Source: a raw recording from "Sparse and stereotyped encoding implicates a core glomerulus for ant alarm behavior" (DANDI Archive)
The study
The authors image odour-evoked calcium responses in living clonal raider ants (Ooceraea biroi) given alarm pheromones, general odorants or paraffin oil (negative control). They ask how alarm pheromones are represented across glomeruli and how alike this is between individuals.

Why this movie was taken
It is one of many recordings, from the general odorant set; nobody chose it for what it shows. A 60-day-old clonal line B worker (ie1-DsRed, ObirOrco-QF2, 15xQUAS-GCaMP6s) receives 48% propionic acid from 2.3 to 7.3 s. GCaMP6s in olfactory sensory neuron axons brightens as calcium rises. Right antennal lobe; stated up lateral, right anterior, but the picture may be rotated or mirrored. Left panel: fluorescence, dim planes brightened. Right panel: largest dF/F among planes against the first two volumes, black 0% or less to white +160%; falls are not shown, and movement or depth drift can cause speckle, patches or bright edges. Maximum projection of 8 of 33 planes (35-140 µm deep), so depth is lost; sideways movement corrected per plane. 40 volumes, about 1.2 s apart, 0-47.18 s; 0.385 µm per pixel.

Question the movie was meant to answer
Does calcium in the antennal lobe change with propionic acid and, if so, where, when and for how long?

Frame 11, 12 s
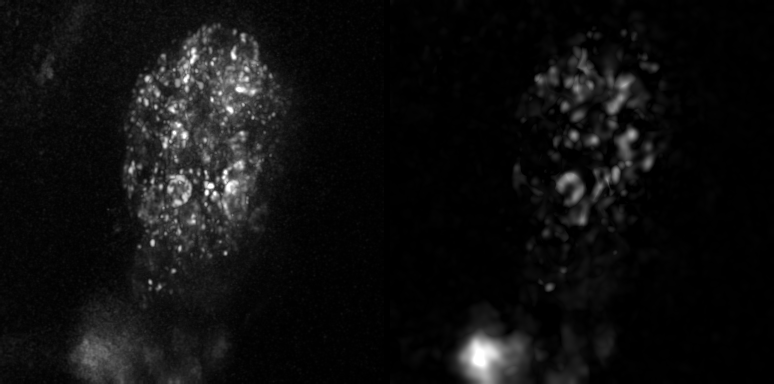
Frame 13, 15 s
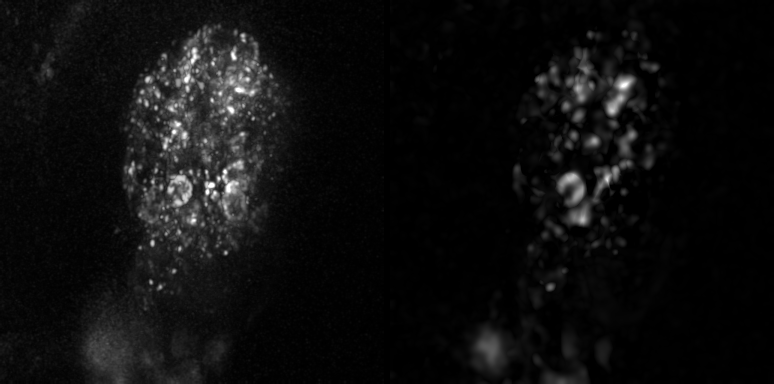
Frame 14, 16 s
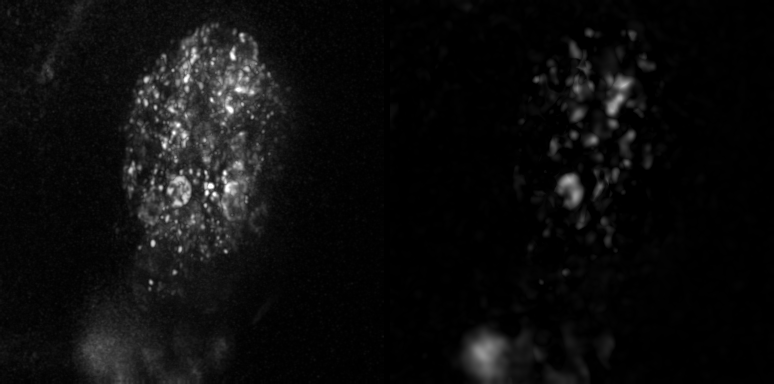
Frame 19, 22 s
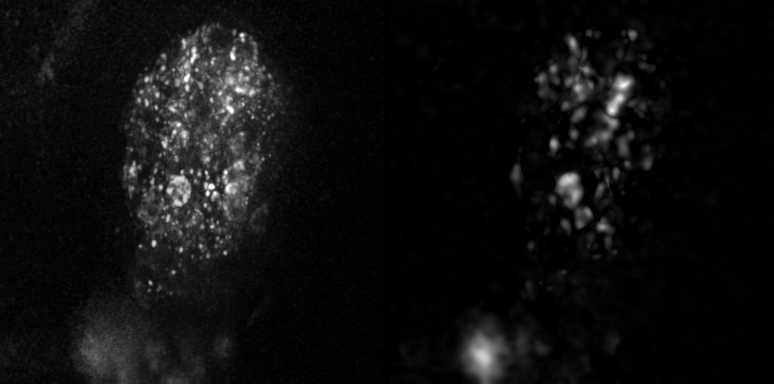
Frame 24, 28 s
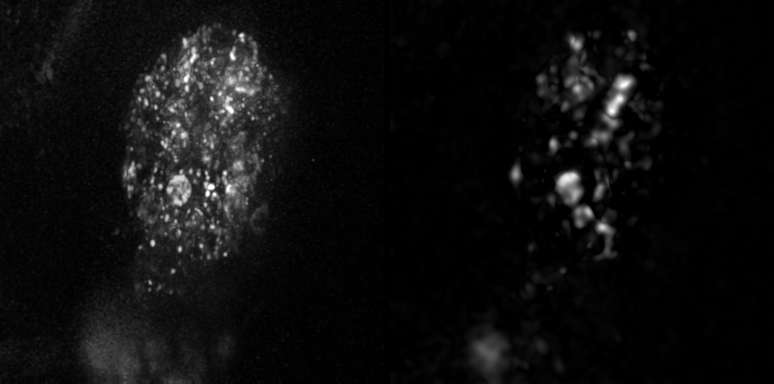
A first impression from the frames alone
Sparse, delayed and very long rise in one Orco-positive axon territory. Seen: one elongated territory separates from its surroundings at about 9.7 s, just after nominal valve closure. It climbs to about +80% by 14.5 s and is still near +90 to +100% at 47 s. It does not share the early patch's abrupt dips. Known: many insect acid receptors are Orco-independent ionotropic receptors, so a strong Orco-axon response to an acid is informative. Inference: the neurons probably answer propionic acid. The missing decline over more than 37 s needs retained acid, prolonged firing, slow sensor recovery or superimposed drift.

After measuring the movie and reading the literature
A late, slow acid response in ant smell centre
In four recordings from three ants given a 5-second puff of propionic acid, a spot in a similar place in the brain's first smell centre brightens mostly after the puff should have ended, but the lack of any fading in this one movie is not repeated and is probably partly caused by the tissue shifting in depth.

Needed tests I could not run come first: paraffin oil, 3D registration, a calcium-insensitive reference and odour measurement at the antenna. Taken alone, the main movie does not carry the claim: on raw fluorescence the territory ranks 4 of 32 local rises at frames 11-14.

The first reader saw one territory brighten late after a 5 s puff of propionic acid and stay bright. The display does show that: 36% at 9.7 s, 92% at 14.5 s, and about 100-130% to the end. But the lobe's fine structure changes throughout with almost no sideways shift, as expected from depth drift. A bright strand lies there at the baseline frames and is then lost, and raw fluorescence never exceeds frame 1. Other patches rise and stay too. The display takes the largest dF/F of eight planes against only two volumes, so drift and baseline choice can produce lasting patches; in the alarm pheromone movie, motion seems to produce 80-90% rises. The 33-plane stack was not available.

Other movies support a response at a similar place. It rises late in 4 of 4 propionic acid movies from 3 ants. In two other ants it is clean: rank 2 of 26 and 1 of 23 local rises, with a steady surround. Half-rise is 10.4-11.7 s in the display and 10.3-14.9 s on raw fluorescence. My masks favour late risers and the site was picked by eye, so the match across ants is inferred. With 3-hexanone in the same ant, 21 of 21 patches half-rise before 9 s, yet one rises to 63% within 8 px of the site; odour selectivity is therefore not shown.

The missing decline repeats in 0 of 3 other movies: 132 to 46%, 91 to 36% amid movement, and about 334 to 197% with a picture change. 3-hexanone patches also fade slowly. I read the plateau here as a slow response plus drift.

The cause of the delay is untested. Late arrival of a sticky acid is simplest: carboxylic acids lag and are partly released after a pulse in another olfactometer, and the companion study takes peaks at frames 9-14. Slow receptors or an off response, seen to propanoic acid in some fly glomeruli, remain possible.

That Orco-lineage axons answer propionic acid is already reported in PMC11265976, which names glomerulus G4; identity with our patch is unknown. The source paper could not be opened. What is left as new is a modest timing difference in three ants.

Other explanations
1. Depth drift alone in the main movie (about 0.25; about 0.1 for all four movies). For: changed morphology, contaminated baseline, many patches that rise and stay, weak raw rank. Against: similar place and time in three ants, steady surround in two.
2. Slow receptor or perireceptor process, or firing after the odour has gone (about 0.2 as main cause of delay). For: half-rise 4-5 s later than boxed 3-hexanone patches in the same ant. Against: nothing direct; odour was not measured.
3. Off response (about 0.1). For: described for propanoic acid in some fly ORN axons. Against: no clear fall during odour in the two clean ants, but bleaching and drift hide small falls.
4. Slow sensor or calcium clearance. 3-hexanone patches also fade slowly, one from about 84 to 40% by 47 s, so slow decay is not special to acid. Probably contributes.
5. A time or air-switch effect independent of odour (about 0.08). Not excluded without a blank; against, 3-hexanone gives 0 of 21 patches later than 9 s.
6. Late arrival of a sticky acid is the account I favour for the delay (about 0.5). For: slow recovery and partial release of carboxylic acids in another olfactometer. Against: a different device, 60 s pulses and ppm levels, so only an analogy.

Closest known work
Nearest: PMC11265976 (opened, passages). Same: species, transgenic line, 60-61 day workers, 48% propionic acid, single-glomerulus responses with Orco-driven GCaMP6s. Different: latency and decay are not discussed in passages read; its 60-day data are listed under dandiset 000773; whether our territory is G4 is unknown. Left as new: only the late onset relative to 3-hexanone, in 4 movies of 3 ants.
PMC5960692 (opened, passages): Drosophila ORN axons show on, off and prolonged responses, propanoic acid included; in most glomeruli the signal is at baseline within the 20 s recording. Differs in species, dose and PID-checked pulses.
PMC3715246 (opened, passages): carboxylic acids recover slowly and are partly released after a pulse; no animals.
PMC13733831 (opened): no match. PMC9941220: not opened.

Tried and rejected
Sideways motion as cause: rejected, shifts 0.4 px or less. Main movie alone as proof: rejected, rank 4 of 32. Permanent plateau: 0 of 3 others. "Sparse": rejected here. Freedom from dips as evidence against drift: rejected, depth drift can be slow. Site silent with 3-hexanone: withdrawn after a wider search found +63% within 8 px. "Strongest rise in both other ants": corrected to rank 2 of 26 and 1 of 23. Alarm pheromone ant as control: discarded, the picture switches with motion and patches rise with it, which also shows that motion alone can fake rises of 80-90% in this display.

